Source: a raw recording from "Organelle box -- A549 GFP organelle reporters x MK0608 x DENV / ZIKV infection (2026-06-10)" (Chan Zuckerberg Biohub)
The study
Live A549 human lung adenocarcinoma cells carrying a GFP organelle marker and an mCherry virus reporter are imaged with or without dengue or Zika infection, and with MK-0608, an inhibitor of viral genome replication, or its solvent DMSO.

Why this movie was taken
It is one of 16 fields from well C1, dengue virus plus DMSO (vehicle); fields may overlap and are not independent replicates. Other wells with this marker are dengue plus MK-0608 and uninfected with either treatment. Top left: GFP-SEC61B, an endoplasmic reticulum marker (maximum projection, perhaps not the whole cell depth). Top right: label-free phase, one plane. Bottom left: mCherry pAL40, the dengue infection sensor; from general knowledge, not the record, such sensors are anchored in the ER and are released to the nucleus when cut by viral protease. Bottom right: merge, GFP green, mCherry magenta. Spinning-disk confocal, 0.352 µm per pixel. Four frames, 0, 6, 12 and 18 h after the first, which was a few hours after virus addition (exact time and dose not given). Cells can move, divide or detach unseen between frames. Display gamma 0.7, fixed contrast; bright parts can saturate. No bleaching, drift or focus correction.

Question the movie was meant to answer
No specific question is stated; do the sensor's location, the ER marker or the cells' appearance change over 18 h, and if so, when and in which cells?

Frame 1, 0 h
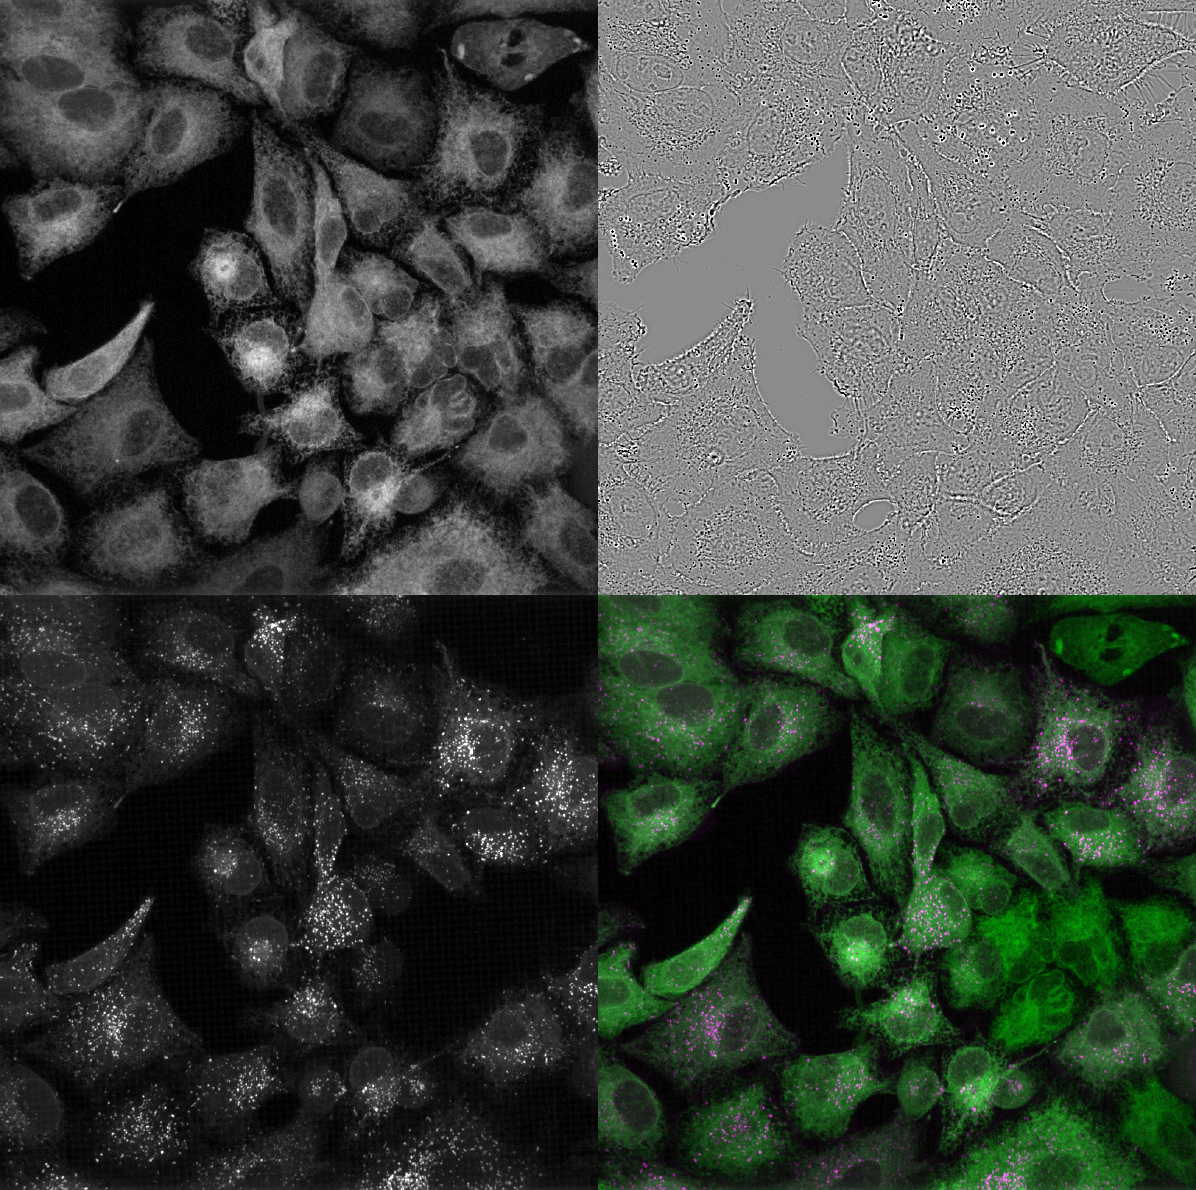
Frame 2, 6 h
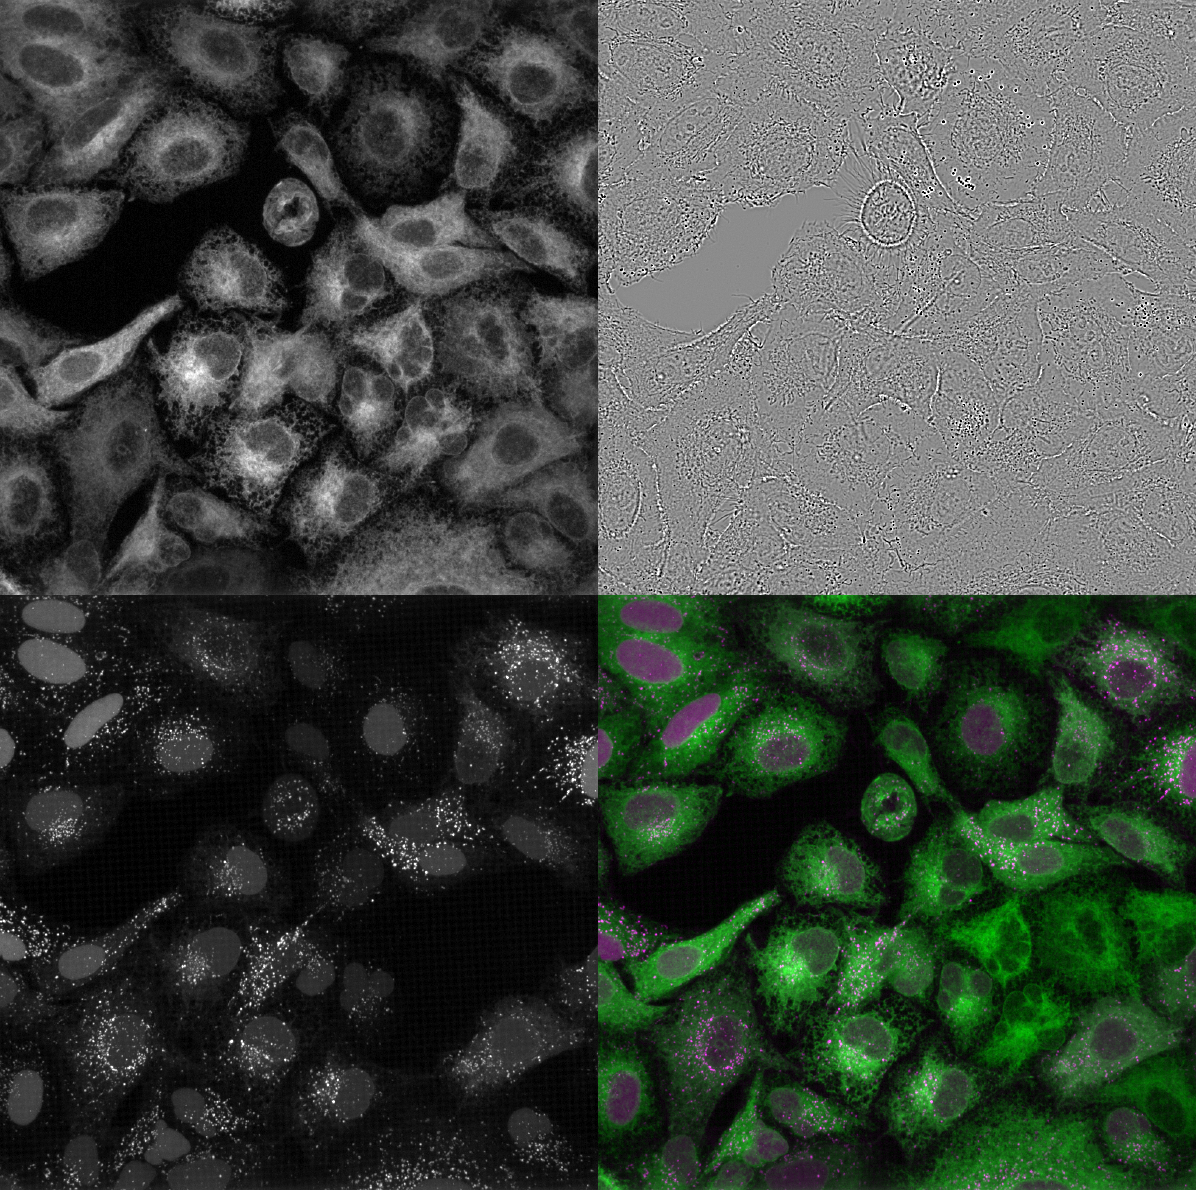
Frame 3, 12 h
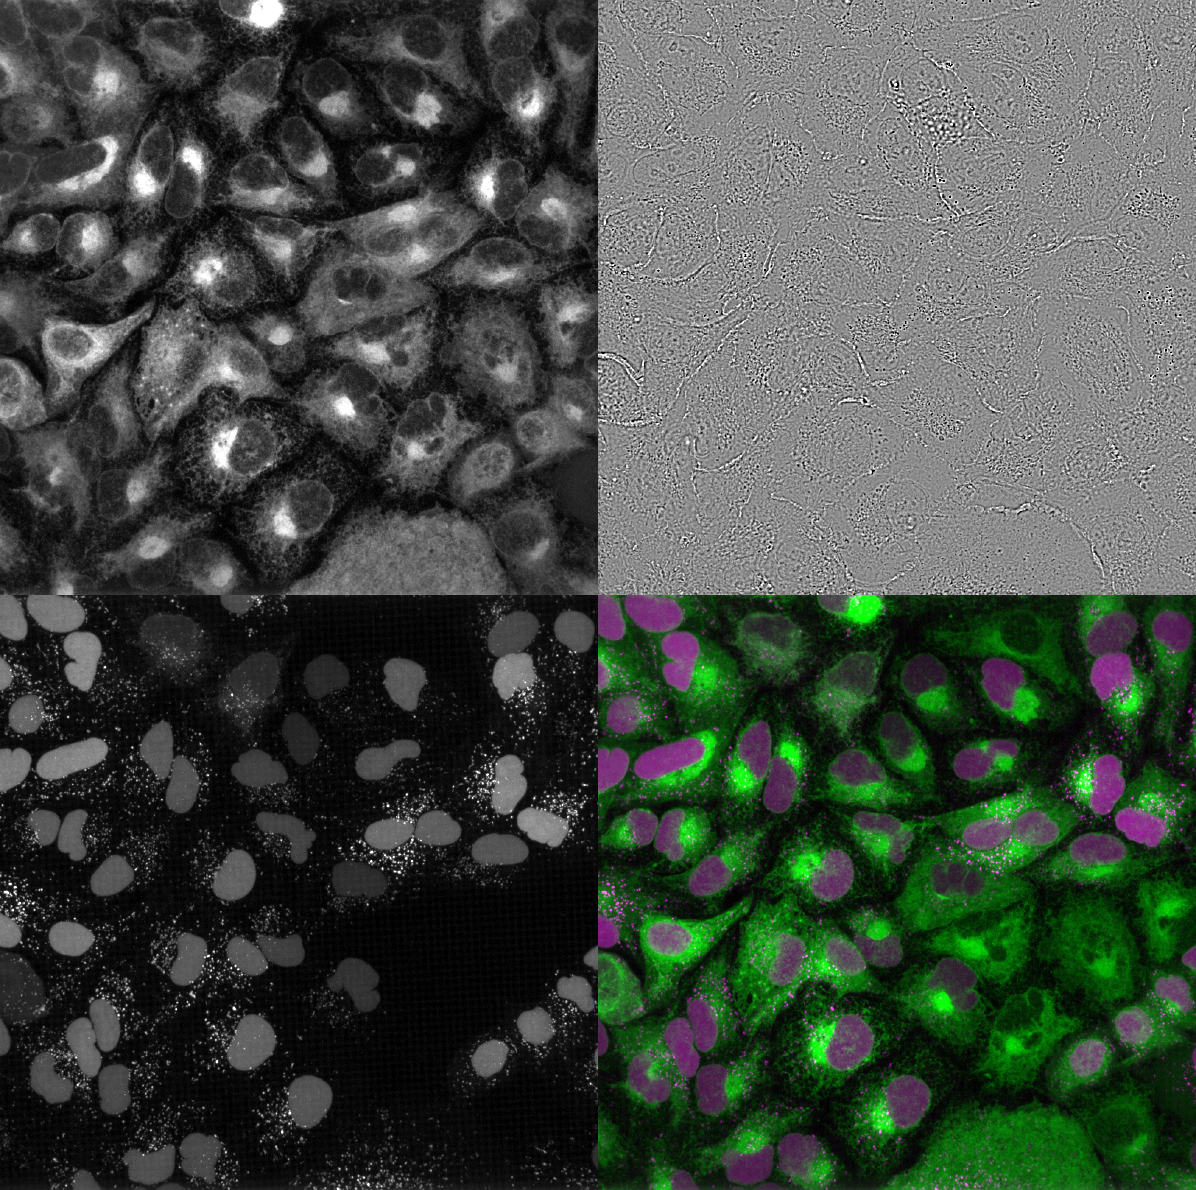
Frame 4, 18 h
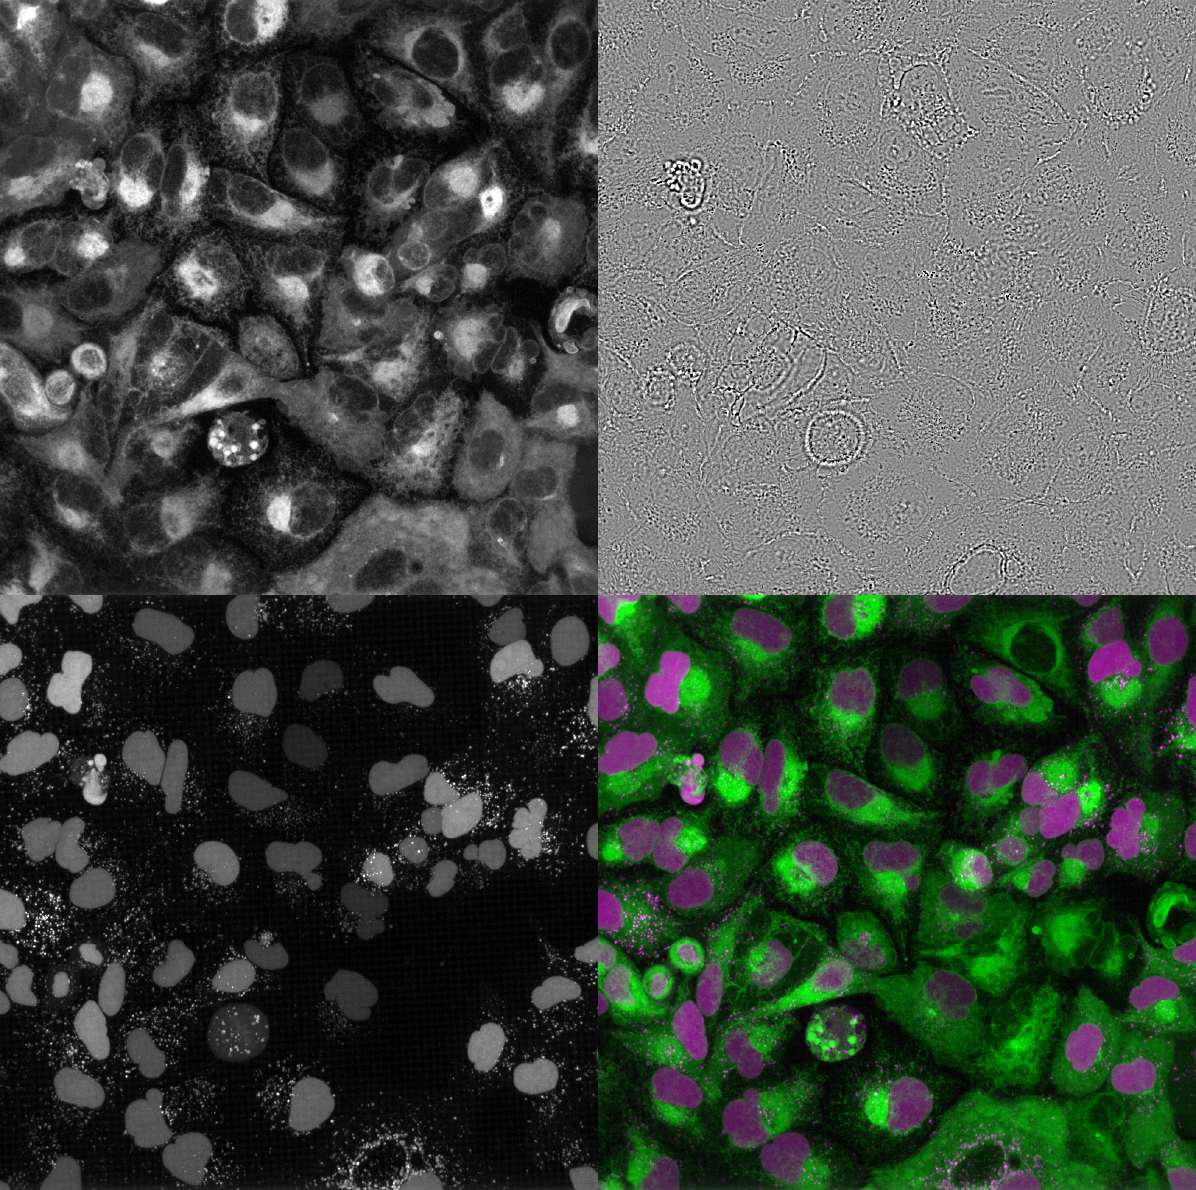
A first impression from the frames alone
A rounded infected cell's ER is split into discrete SEC61B globules rather than a mitotic network. Frames: at 12 h a cell here has a dense ER mass beside an mCherry-filled nucleus. At 18 h a round, phase-sharp cell holds several separate SEC61B globules, with mCherry spread through its body and a few puncta. The rounded 6 h cell, by contrast, has a continuous ER shell around a dark centre. Inference: a compact virus-associated ER mass may not be able to return to the ordinary mitotic ER layout, and instead breaks into pieces when the cell enters mitosis. That would show how replication membranes are partitioned, or why remodelled cells divide badly. Vesiculation of the ER in a dying cell fits equally well. Identity across the 6 h interval is by position only.

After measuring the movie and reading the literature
One rounded dengue cell shows globular ER
In one dengue-exposed cell a clump of internal membrane (ER) seen at 12 h is replaced at 18 h by about a dozen bright balls in a rounded cell, but two other rounded cells kept a single clump and whether any of the three was dividing or dying could not be tested.

The decisive tests are missing. There is no DNA, spindle or death label, no frame between 12 and 18 h, and no z-slices, so mitosis, death and the route from mass to globules cannot be tested.

In the three dengue+DMSO fields opened, bright SEC61B area rises from 0.1-0.2% at 6 h to 1.4-1.7% at 12 h and later, but stays at 0.03-0.45% in the MK-0608 and uninfected fields. In the images this is a compact ER mass beside the nucleus, of a kind already published (PMC10754076).

The reported cell is real. At 12 h it has one mass. At 18 h, about 5 µm away, stands a round, smooth cell with 13 bright ER peaks; eight measured are 1.8-4.3 µm wide, four of them clipped. Some are separate and round, others fused. The similar neighbour is present separately at both times, so identity is likely. The globules do not follow mCherry. Its ER contrast exceeds that of three other round sensor-filled cells, though two of those hold a few small round pieces as well. Maximum projection through an incomplete depth of a tall cell could make folds of one connected mass look separate.

Is it mitosis? The sensor is spread through the body at about a third of its nuclear level, and phase shows fibres without blebs, unlike shrunken cells in the same field. Against this, dying cells can also leak nuclear protein, dark holes are present, summed sensor and GFP signals both fall, and a possible chromosome strip is no stronger than in a comparison cell. I put mitosis at 55% and early death at 40%.

The proposed rule fails on count. Of three rounded 18 h cells with a likely earlier mass, one is globular and two keep one block; one of those two lacks sensor signal and the other is cut by the frame edge. Round sensor-filled cells without a clear earlier mass had sheet-like ER, and one sensor-positive cell without a mass at 12 h appears as a daughter pair with smooth ER at 18 h. No globular round cell was found in five other movies. These cells were picked by eye, and the dengue fields share one well and may overlap.

No paper comes with the data, and ten searches found none following a flavivirus ER mass through cell rounding. What remains new is small: one globular case and two retained blocks, cause unknown.

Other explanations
(a) ER vesiculation in an early dying cell, about 40%. For: single late case, vacuole-like holes, vesicular ER known in dying A549 cells with another trigger (PMC11938384). Against: no blebs or shrinkage, sensor retained, fibres. Not excluded.
(b) Ordinary mitotic ER, <5% as a full account. Rounded cells in dengue and uninfected fields show sheets or rings, sometimes one bright blob or patch (uninfected 0_11_001001 at 6 h), none with a dozen globules; few were available and chosen by eye.
(c) Projection or display: bright round GFP objects are not made by bleed-through or fixed contrast. But a maximum projection of an incomplete depth through a tall rounded cell could make folds of one connected mass look like separate balls, about 15%. Count, size and separateness are therefore uncertain.
(d) Wrong identity across 6 h, about 10%; the neighbour is accounted for.
(e) Several clusters already before rounding: the 12 h frame shows one mass, the interval is unseen.
(b)-(e) concern different parts of the claim and overlap, so they do not sum with (a).

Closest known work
Nearest: PMC10754076 (passages opened). Live flavivirus ER clusters grow, merge and converge into a perinuclear main compartment; division of clusters hardly observed. Same: the compact mass. Differs: no hit for mitosis/mitotic in the text; left as new is only one rounded cell with globular ER and two with a retained block.
PMC9640912 (passages opened): dengue protease reporter with ER marker, live U2OS; no passage found on mitosis.
PMC12143881 (passages opened): aggregates of a misfolding ER reporter are cleared through mitosis; no virus.
PMC11938384 (passages opened): ER vesiculation in dying A549 cells; chemical trigger.
PMC8430881 (passages opened): spherical, mobile, reversible OSER bodies in plants; nothing on mitosis in the passages returned.
PMC13337110 (keyword look only; abstract): normal mitotic ER.
PMC3366941, PMC8026990 (abstracts only): early dengue ER rearrangement; stress whorls containing Sec61.

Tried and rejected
Blob scan of all 24 frames: target had most neighbours in its frame (8 within 28 px), but a textured interphase cell at main 12 h scored 9, and by eye is faint puncta. Not specific; gives no rate. Totals before/after (mCherry 484 to 216; GFP r=32 px 1092 to 798): both fall; projection and clipping prevent reading this as loss or conservation. Central mCherry strip as a metaphase plate: too weak. GFP area at grey 200 or above: 1.4-1.7% at 12-18 h in three dengue+DMSO fields, 0.03-0.45% in the other three; shows the mass, not globules. Rounded comparison cells were hand-picked, not exhaustively counted. One C1 field, one MK-0608 field and both uninfected+MK-0608 fields were not opened (limit 5).

